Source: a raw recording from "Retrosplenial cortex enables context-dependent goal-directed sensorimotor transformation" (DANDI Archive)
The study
Thirsty head-fixed mice learn to lick for water within 1 s of a 3 ms whisker deflection, but only in one of two background noises alternating every 20 trials; licking after a 10 ms tone is always rewarded. The authors ask how context changes cortical activity flow from sensation to movement.

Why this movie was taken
One of many sessions imaging left dorsal cortex through the cleared skull with calcium indicators or calcium-insensitive controls. This is a control: awake mouse PB194, GFP (line inferred), so brightness reflects blood, movement or stray light, not calcium. One grey panel shows dF/F minus each pixel's 25th percentile, -2.0% (black) to +4.1% (white), without haemodynamic correction. Anterior is right, lateral up, midline at the bottom; top right is outside the brain. Single cells are unresolved. Each of 200 frames averages 15 raw frames at 100 Hz (0.15 s), hiding faster changes; 27.8 µm pixels, picture enlarged 2x. Brown noise (whisker rewarded): whisker deflection 2.9 s, no lick; no-stimulus trial 12.3 s, no lick; tone 20.4 s, first lick about 20.8 s, water; whisker deflection 28.6 s, no lick. Other movements are unlisted.

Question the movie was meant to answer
Without a calcium signal, does brightness change around stimuli, licking or at other times, and if so where and when?

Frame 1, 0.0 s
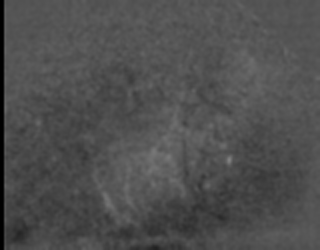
The system is the left dorsal cortex of an awake mouse, where neurons carrying calcium-insensitive GFP lie beneath a branching network of pial vessels and capillaries. GFP does not report spiking, so the blood matters most here: haemoglobin absorbs both the excitation and the emitted light, and more blood dims the tissue while less brightens it. From other work, active neurons and astrocytes signal arterioles to dilate, raising local blood volume over about a second or more, while arousal and movement drive broader vascular changes. Licking or whisking can also shift the brain slightly under the skull. The coming whisker deflections, no-stimulus trial and rewarded tone will test how much of this appears without a calcium signal.

At this moment, before any listed stimulus, the cortex sits close to its low reference level, with differences of only a fraction of a percent. Medial cortex midway along the hemisphere is slightly brighter, while tissue nearer the midline and anteromedially is slightly darker, probably reflecting uneven blood volume. Thin bright and dark lines follow what look like vessels, consistent with small changes in calibre or a slight displacement of the brain; one frame cannot separate these.

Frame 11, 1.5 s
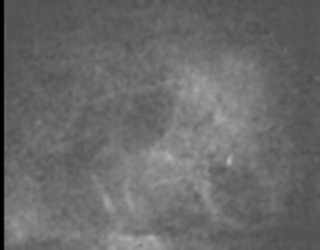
The cortex is changing brightness on its own, before any listed stimulus, in two phases. From about 0.3 to 1.2 s, central and anterolateral cortex brighten smoothly to about 1 to 1.5% above the reference level, along with a branching vessel-like line running between them. Because GFP does not follow spiking, this probably reflects falling blood volume as vessels narrow, letting more light in and out of the tissue. A rounded patch behind that line brightens less, so the change is regionally uneven.

Then, within a single 0.15 s step at 1.5 s, the dark posteromedial corner and midline rise by about 1.5%, and a new bright line appears anteromedially, running toward the midline. These places fit the sagittal sinus and a vein draining into it. In other work, mice starting to run quickly lose blood from such draining veins (PMC11931294), so an unlisted body or face movement, emptying veins or shifting the brain slightly, fits this jump better than arteriolar tone. The branching line fades and the patch behind it dims at the same time, perhaps as that tissue begins to fill. Signals of this size could be mistaken for spontaneous activity in a calcium recording.

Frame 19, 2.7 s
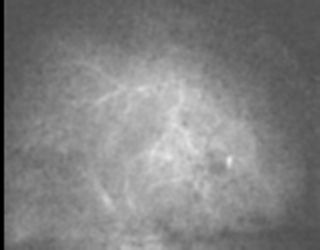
Cortical blood volume probably rises and then falls over this interval, all before the whisker deflection at 2.9 s. From 1.5 to about 2.0 s, the patch behind the branching vessel darkens and spreads, and the bright anterolateral cortex fades to near reference, as expected if dilating vessels absorb more light. The trend reverses by 2.1 s, and by 2.5 s central cortex is roughly 2% above reference, with little further gain by 2.7 s.

The branching lines brighten most and recur where they did before 1.2 s, which fits repeated narrowing of the same surface vessels, probably arteries; uniform stray light would not pick them out. Yet a rise within about 0.4 s is fast for vascular tone alone, so an unlisted movement shifting the brain or its blood may contribute. The coming deflection therefore starts from an elevated, unstable baseline.

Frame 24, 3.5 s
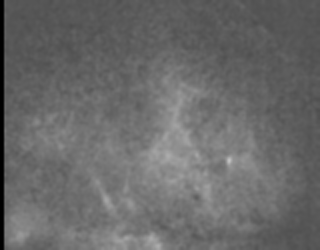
Cortical blood volume is probably rising again around the whisker deflection at 2.9 s, dimming the GFP. Central cortex has already slipped slightly by 2.85 s, then falls steadily, reaching about 1% above reference by 3.5 s. The fall is uneven: lateral somatosensory cortex, including whisker S1, loses more than 1% between 3.0 and 3.5 s and nears reference, while posterior, probably visual, cortex loses only about 0.4% and stays near 0.8% above. The posterolateral vessel line disappears into its surroundings, while the central branch and medial lines outlast it, as if vessels were refilling unevenly.

No focal brightening appears in lateral somatosensory cortex after the deflection, as expected without a calcium signal. Its steeper dimming could include an evoked rise in blood volume, but the broad decline began at or before the deflection and resembles the unprompted fall from 1.5 to 2.0 s. In other work, pial arteries of awake mice keep widening until 1.3 to 2 s after a brief whisker stimulus (PMC7481125), so any evoked part would be just starting. Midline tissue stays bright, perhaps reflecting movement or separate drainage.

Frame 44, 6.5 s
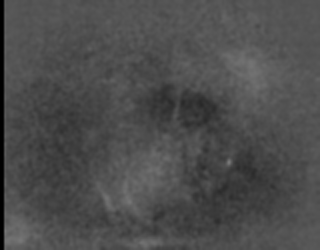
Cortical blood volume probably surges between 6.0 and 6.5 s, dimming GFP across much of the hemisphere without any listed stimulus. Until 6.0 s, central cortex fluctuates around 1% above reference. Posterior, central and anteromedial cortex then fall below reference, by nearly 1% around tongue and jaw somatosensory cortex, while medial cortex and an anterolateral patch stay slightly brighter. Such broad dimming fits added haemoglobin across the capillary bed better than displacement alone, and the central vessel line survives as a bright strip between two dark patches. An unlisted movement or arousal change may have triggered it; at 3.6 s after the deflection, a direct whisker response is unlikely.

Earlier, the decline after the deflection bottoms out at 3.75 s, 0.85 s after the whisker moved. Whisker S1 and S2 and a vessel-like streak through them dip about 0.3% below reference while most other cortex stays 0.5 to 0.8% above, and a narrow line in front of the central branch darkens too. This is the place where evoked dilation would be expected, but it recovers within about 0.3 s, faster than such dilation usually does, and starts from a broad fall already under way. One trial cannot separate evoked filling from a spontaneous one.

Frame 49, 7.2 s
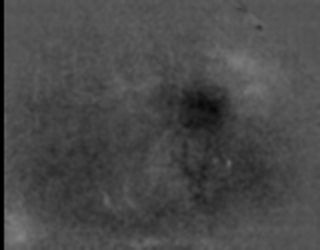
The dimming surge peaks and begins to reverse, probably as cortical blood volume rises and then drops. Between 6.5 and 6.9 s the dimming spreads through posterior, central and anteromedial cortex and overtakes the brighter medial area. Tissue just in front of the central vessel line, in or next to tongue and jaw somatosensory cortex, darkens most, by about 2% or more, since it reaches the display floor. An unlisted mouth movement could explain such a focus. By 7.2 s lateral cortex has regained more than half of its loss and posterior cortex about half, while this patch and the tissue near the midline lag, which fits local differences in filling and drainage. The vessel line fades into its surroundings, and a thin dark streak persists medial to the patch, perhaps a blood-filled vessel.

Anterolateral cortex and the posteromedial corner stay bright, so this is not uniform lamp or stray-light drift. Fine dark marks beyond the anterolateral brain edge sharpen from 6.8 s, suggesting movement, and the fast rebound also allows for displacement. With no listed stimulus, a compact patch this strong could pass for localised suppression in uncorrected calcium data.

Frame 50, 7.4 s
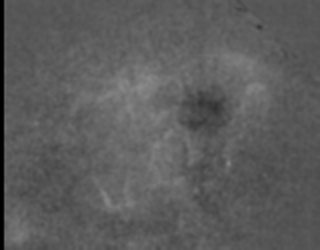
Cortical blood volume probably keeps falling as the surge ends, letting GFP brighten. Within one 0.15 s frame, central and medial cortex rise from below reference to slightly above it, the fastest broad brightening so far, while far posteromedial tissue stays a little dark.

The patch over tongue and jaw somatosensory cortex, in front of the central vessel line, also brightens but stays about 0.6% below reference, in the same place. Because it and its surroundings rise by roughly similar amounts, a shared recovery may be overlaid on a slower local one, such as a small territory still holding extra blood.

Thin bright lines re-emerge posterolaterally and posteromedially, where surface vessels probably run. So rapid a rise is hard to explain by arterioles constricting alone, and more dark marks appear beyond the anterolateral brain edge, so an unlisted movement probably contributes. The fixed patch, however, argues against a simple sideways shift.

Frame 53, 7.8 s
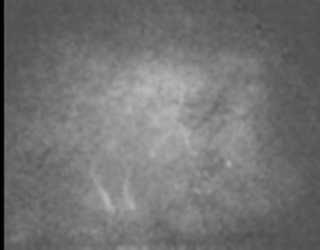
Cortical blood volume probably keeps falling, and GFP brightness overshoots reference instead of settling there. Central cortex climbs steadily from about 0.5% to nearly 2% above reference by 7.8 s, close to its level at 2.5 s, while the lateral and anterior margins stay near reference. The two posteromedial lines strengthen and the central branch reappears, so the same surface vessels, probably arteries, seem to be narrowing again after the surge.

The patch over tongue and jaw somatosensory cortex now catches up, rising faster than its surroundings from about 0.6% below reference to roughly 1% above. Its lag was therefore brief, which fits a small territory clearing late. Thin oblique dark streaks remain inside it, perhaps small veins still carrying extra blood.

The marks beyond the anterolateral brain edge fade by 7.8 s, though this alone does not show that the mouse has stopped moving. In a calcium recording, this rebound could mimic widespread activation without a stimulus.

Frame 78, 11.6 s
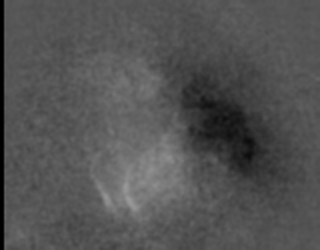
Cortical blood volume probably rises again here, first slowly and then in a sharp local surge that dims GFP in anterior cortex. Central cortex stays near 1.5% above reference at 8.4 s, and the lagging patch has now caught up. Brightness then ebbs from about 9 s, earliest anterolaterally, leaving medial cortex brightest, between about 1 and 2% above reference.

Between 10.9 and 11.6 s, an oblique band running from just in front of the central branch toward anteromedial cortex falls to about 1.5% below reference. It spans tongue and jaw sensory and motor cortex, with its darkest part further forward than the patch at 6.9 s, which it partly includes, so this orofacial territory seems prone to local filling. Active neurons may be dilating its arterioles, perhaps with an unlisted mouth movement. The posteromedial lines stay bright and in place, arguing against bulk displacement. Dark marks return beyond the brain edge at 8.4 s, which also suggests movement.

The surge precedes the no-stimulus trial, so it is not a stimulus response.

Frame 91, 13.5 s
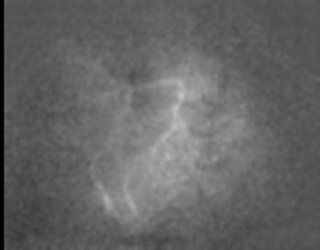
Cortical blood volume probably drains from the orofacial band, rises broadly, then falls quickly, so GFP dims and rebounds around the no-stimulus trial at 12.3 s. The band recovers more than halfway by 12.3 s. Then, within one 0.15 s step by 12.45 s, the midline drops by over 1% and the posteromedial corner by nearly as much, reversing the jump at 1.5 s, while most of the cortex dims too and the band deepens. A dark oblique line appears anteromedially, where a vein probably drains to the midline. Since nothing was delivered, an unlisted movement that shifts the brain or refills large veins is the likeliest trigger; arterioles alone are too slow.

By 12.9 s the band is clearing while a lateral patch, probably somatosensory cortex, peaks at about 1% below reference. These territories therefore fill and drain on different schedules, which uniform light drift or a rigid shift alone would not produce. The vessel branch crossing the patch stays bright, suggesting extra blood mainly in the capillary bed rather than in a widened surface artery.

By 13.5 s central cortex is over 1% above reference and the central vessel is brightest, while the lateral patch lags. Uncorrected, this sequence could mimic activity moving between orofacial and other somatosensory cortex.

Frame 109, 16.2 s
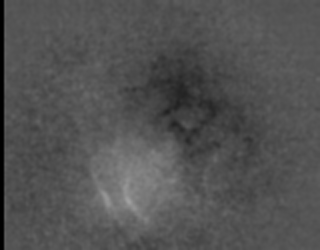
Cortical blood volume probably keeps falling until about 14.8 s, then surges back, so GFP brightens and sharply dims with no listed stimulus. The lagging lateral patch fills in by 14.4 s, and cortex around the central branch, including tongue and jaw somatosensory cortex, peaks near 2.5 to 3% above reference. Brightness slips from 15.0 s, falls fastest between 15.3 and 15.6 s, and at 16.2 s reaches about 1% below reference around the central branch.

Unlike at 13.5 s, the central branch does not stay bright: it vanishes into the dimming tissue, and short dark segments appear along or beside its former course. This fits dilation of a surface artery feeding the darkened territory, though slight displacement could also shade its edges. Posteromedial cortex and its two vessel lines stay about 1% above reference, so filling is regional rather than a lamp change. Uncorrected, this could mimic orofacial and sensorimotor suppression.

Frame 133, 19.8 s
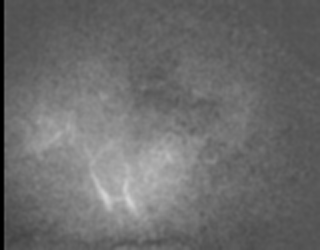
Cortical blood volume probably falls, surges once more and then falls unevenly, all before the tone at 20.4 s. The front of the dimmed territory clears first, leaving a patch behind the central branch at 16.8 s. By 17.4 s this patch is near or above reference, and medial cortex stays more than 1% above it through 18.6 s.

At 19.2 s that patch and an arc of anterior cortex dim to nearly 1% below reference while posterior, probably visual, cortex holds about 0.5% above, then brightens from 19.35 s. Such regional differences fit local filling better than lamp drift. Unlike at 16.2 s, the central branch stays faintly bright within the dimming, so tissue here can fill without the trunk visibly darkening.

By 19.8 s posterior and medial cortex reach roughly 1.5 to 2% above reference and the posteromedial vessel lines strengthen, but the central patch lags. A dark curve at the midline suggests slight movement as well. The tone will therefore arrive on a changing, uneven baseline.

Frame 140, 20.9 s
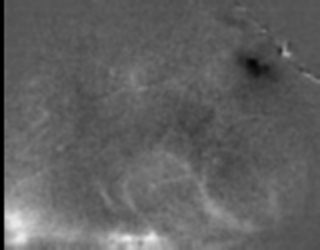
The brain probably shifts within the skull as the mouse starts its licking response, and blood leaves the large veins or is displaced within them. Cortical blood volume was probably already rising: posterior and medial GFP dims from 19.8 to 20.4 s, so that decline starts before the tone. By 20.6 s the anterolateral brain edge and midline brighten, slightly before the first detected lick at about 20.8 s, perhaps as face or body muscles engage.

Between 20.7 and 20.9 s the posteromedial corner and midline climb from about 1% to well over 2%, with local peaks near 3.5%, while a compact spot inside the anterolateral edge falls to more than 1.5% below reference. Opposite changes at these borders, within half a second of the tone, fit displacement or venous pressure better than arteriolar dilation, which is usually slower.

An oblique anteromedial line brightens as the posteromedial lines fade. It runs toward the midline and is probably a draining vein; in other work such veins lose blood soon after a mouse starts to run, before arteries fill (PMC11931294). Uncorrected, the dark spot could pass for frontal suppression during licking.

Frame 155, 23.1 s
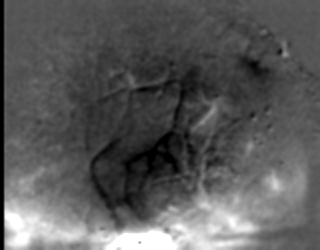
Surface arteries probably dilate after the mouse begins licking, filling a branching network in central and medial cortex and absorbing GFP light. Both the central branch and the posteromedial vessels turn from bright to dark by about 21.3 s, some 0.9 s after the tone, and medial parts of the network reach roughly 2% below reference by 23.1 s. These vessels brightened when cortical blood volume seemed low, so their shared reversal supports changing arterial calibre.

The movement signs come in two bouts. The frontal spot is dark from 20.7 to 21.8 s, vanishes by 22.05 s and darkens again from about 22.4 s, when the midline and posteromedial corner brighten further; licking bouts or other mouth and face movements could do this, whereas slow dilation could not. Around the gap, much of the cortex brightens, reaching about 2% in the lateral cortex near the central branch and over 2.5% anteromedially by 22.4 to 22.6 s, then dims again. The vessel network stays dark throughout, so tissue brightness and arterial filling partly separate.

The midline exceeds 4%, and the anteromedial branching line stays bright, probably veins holding less blood. Adjacent bright and dark edges still imply some displacement. Uncorrected, the lateral brightening could mimic sensory activity during drinking.

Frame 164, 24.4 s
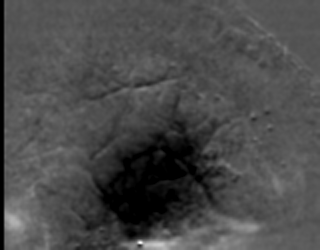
Blood probably now fills the capillary bed of medial cortex, downstream of the arteries that dilated after licking began. At 23.6 s the tissue between the dark branches suddenly dims and the network merges into one patch. The patch lightens slightly by 23.9 s, then deepens again, with about half of it at or below the 2% display floor by 24.4 s. From its position, it probably covers hindlimb sensorimotor cortex, so body movement as well as licking could have driven it. The lateral branch stays dark, so dilation there continues, while the posteromedial vessels are lost within or beside the dark patch.

The midline falls from above 4% to near reference along much of its length, mostly from 23.6 s, and the frontal spot is gone by 23.7 s. A dark line emerges where the anteromedial bright branch fades, perhaps a vein refilling. These fast, shared changes fit release of displacement or venous pressure as a movement ends, which may also explain part of the sudden dimming of the patch. Shifting paired edges on the lateral branch and a returning anterolateral edge line show that displacement persists. Uncorrected, the patch could pass for prolonged medial suppression.

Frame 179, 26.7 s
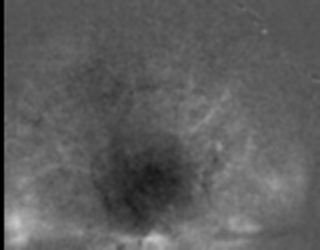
Blood probably stays in medial cortex until about 26 s, then leaves quickly. Through 25.2 s the lateral branch remains dark, so surface arteries are still wide there, while the trunk of the central branch loses contrast. The patch pulses rather than fading steadily: it is deepest near 25.4 and 25.9 s, with a brief lightening between. By 25.9 s it is rounder and has lost most of its vessel detail, as expected if blood remains mainly in the tissue bed, though clipping at the display floor hides both its true depth and any vessels inside it.

Between 25.9 and 26.4 s the patch rises from near the floor to about 1% below reference on average, with less change by 26.7 s, and the midline and retrosplenial cortex brighten in the same half second. So fast a shared rebound suggests that movement or venous pressure contributes. Tissue in front of the central branch, including tongue and jaw somatosensory cortex, brightens from 25.5 s, and a thin line there brightens, perhaps a narrowing vessel. The edge line largely disappears by 26.4 s, so a movement may be ending. The residual patch, over 6 s after the tone, could bias the baseline for the coming whisker deflection.

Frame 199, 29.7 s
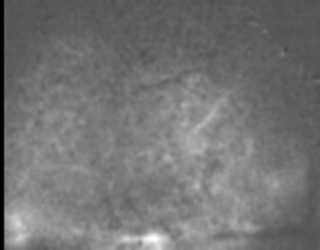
Cortical blood volume probably falls, rises and falls again, so the medial dimming clears in waves rather than decaying smoothly. At 27.2 s the central branch and its side branches show dark again while the medial patch stays below reference, so the arteries have not simply closed ahead of the tissue. By 27.8 s vessels and patch have faded together and the patch is close to reference.

Both darken again by 28.2 s and further by 28.7 s. Because this refilling starts before the whisker deflection at 28.6 s, it is not evoked, though it does lower the baseline. By 29.3 s most tissue brightens, and by 29.7 s central cortex is roughly 1% above reference, leaving only a faint dark trace of the branch.

No focal somatosensory dimming follows the deflection. Whisker S1 brightens by about half a percent by 29.1 s, then pauses before rising again; a small evoked filling could hide in that pause, but it is no larger than spontaneous regional differences elsewhere in the movie. The broad rebound resembles earlier unprompted ones, so it is probably spontaneous vascular fluctuation, with some displacement possible. Uncorrected, averaging to this stimulus could create a false medial response.

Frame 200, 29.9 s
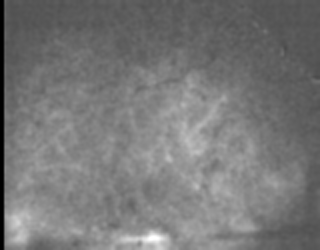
Cortical blood volume is probably still falling slightly, or levelling off, at the end of the recording. Central and medial GFP brightens by only a few tenths of a percent, to about 1% above reference, hardly more than flicker between frames. The fast part of the rebound is therefore over. The bright line in front of the central branch, the faint dark trace of the branch itself and the bright midline patch all stay in place, so there is no sign of a large displacement.

At 1.3 s after the whisker deflection, when evoked dilation could be appearing in other work, somatosensory cortex shows no focal dimming. A small response could be hidden in this broad rise, and the recording ends too soon to exclude a later one.

Across this movie, GFP brightness changes by several percent without a calcium signal. The strongest changes surround licking, but sizeable ones also arise unprompted, probably from blood volume and movement together.

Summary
Haemoglobin in pial vessels and capillaries absorbs the light that excites GFP and the light it emits, so this cortex probably dims as it fills with blood and brightens as it drains, with brain movement adding edge changes. Before any reward, brightness rose and fell repeatedly: it was high near 2.7, 8, 14.7 and 19.8 s, and low near 6.9, 12.6 and 16.2 s. Orofacial, lateral somatosensory and medial territories often changed on different schedules; the deepest early dimming, about 2% at 6.9 s, sat on tongue and jaw somatosensory cortex. The midline also jumped up at 1.5 s and down at 12.45 s, each within 0.15 s, too fast for arterioles.

Around the rewarded tone (20.4 s) and first lick (about 20.8 s), the midline, brain edge and a probable draining vein brightened from about 20.6 s, fitting displacement or venous emptying. An arterial network turned dark by 21.3 s and merged with a medial patch, probably hindlimb sensorimotor cortex, partly at or below the display floor by 24.4 s. This cleared in waves, with central cortex about 1% above reference by 29.9 s.

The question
Yes: brightness changes by several percent without a calcium signal. The largest changes follow the tone and licking: midline and edges from 20.6 s, vessels from 21.3 s and medial cortex at 23.6–26.4 s. Broad changes also occur with no listed stimulus, including 6.0–7.8 s and 14.7–16.2 s. After the first whisker deflection (2.9 s), whisker S1 and S2 dip more than most cortex, lowest at 3.75 s, but within a broad fall that began at or before the stimulus; the second (28.6 s) gives no such dip. At the no-stimulus trial (12.3 s), the orofacial dimming began earlier, but an abrupt midline drop and wider dimming came at 12.45 s although nothing was delivered.

The movie answers where and when clearly, but why only partly. It contains one tone, two unlicked deflections and no movement record, so it cannot separate tone, licking, blood and displacement, or decide whether the dip at 3.75 s was evoked. In another clip of this mouse, the same midline, vein and frontal-spot pattern follows a whisker deflection without a lick, so it probably marks movement rather than licking itself.

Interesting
1. The central branch and posteromedial vessels are bright at 13.5 s and dark at 23.1 s, while an oblique line in front of the branch is dark at 3.75 s and bright at 23.1 and 29.9 s. These may be arteries changing calibre and a vein with different timing. Moderately sure; two-photon imaging of labelled plasma, with arteries and veins identified, would test this.

2. Before the tone, the main bright phases are roughly 5–7 s apart. This could be movement- or arousal-linked, or vasomotion, which in awake mice has been studied at 0.05–0.25 Hz (PMC12361817). Low confidence, with so few cycles; longer recordings with pupil, face and breathing measurements, and reflectance at haemoglobin-absorbing wavelengths, would help.

3. The midline exceeds 4% during licking and remains bright in part at 29.9 s. The sagittal sinus and its draining veins may hold less blood, as the draining veins do early in running in other work (PMC11931294), or the brain may be lastingly displaced. Low confidence; tracking bone-fixed and brain-surface landmarks while measuring sinus diameter would separate these.

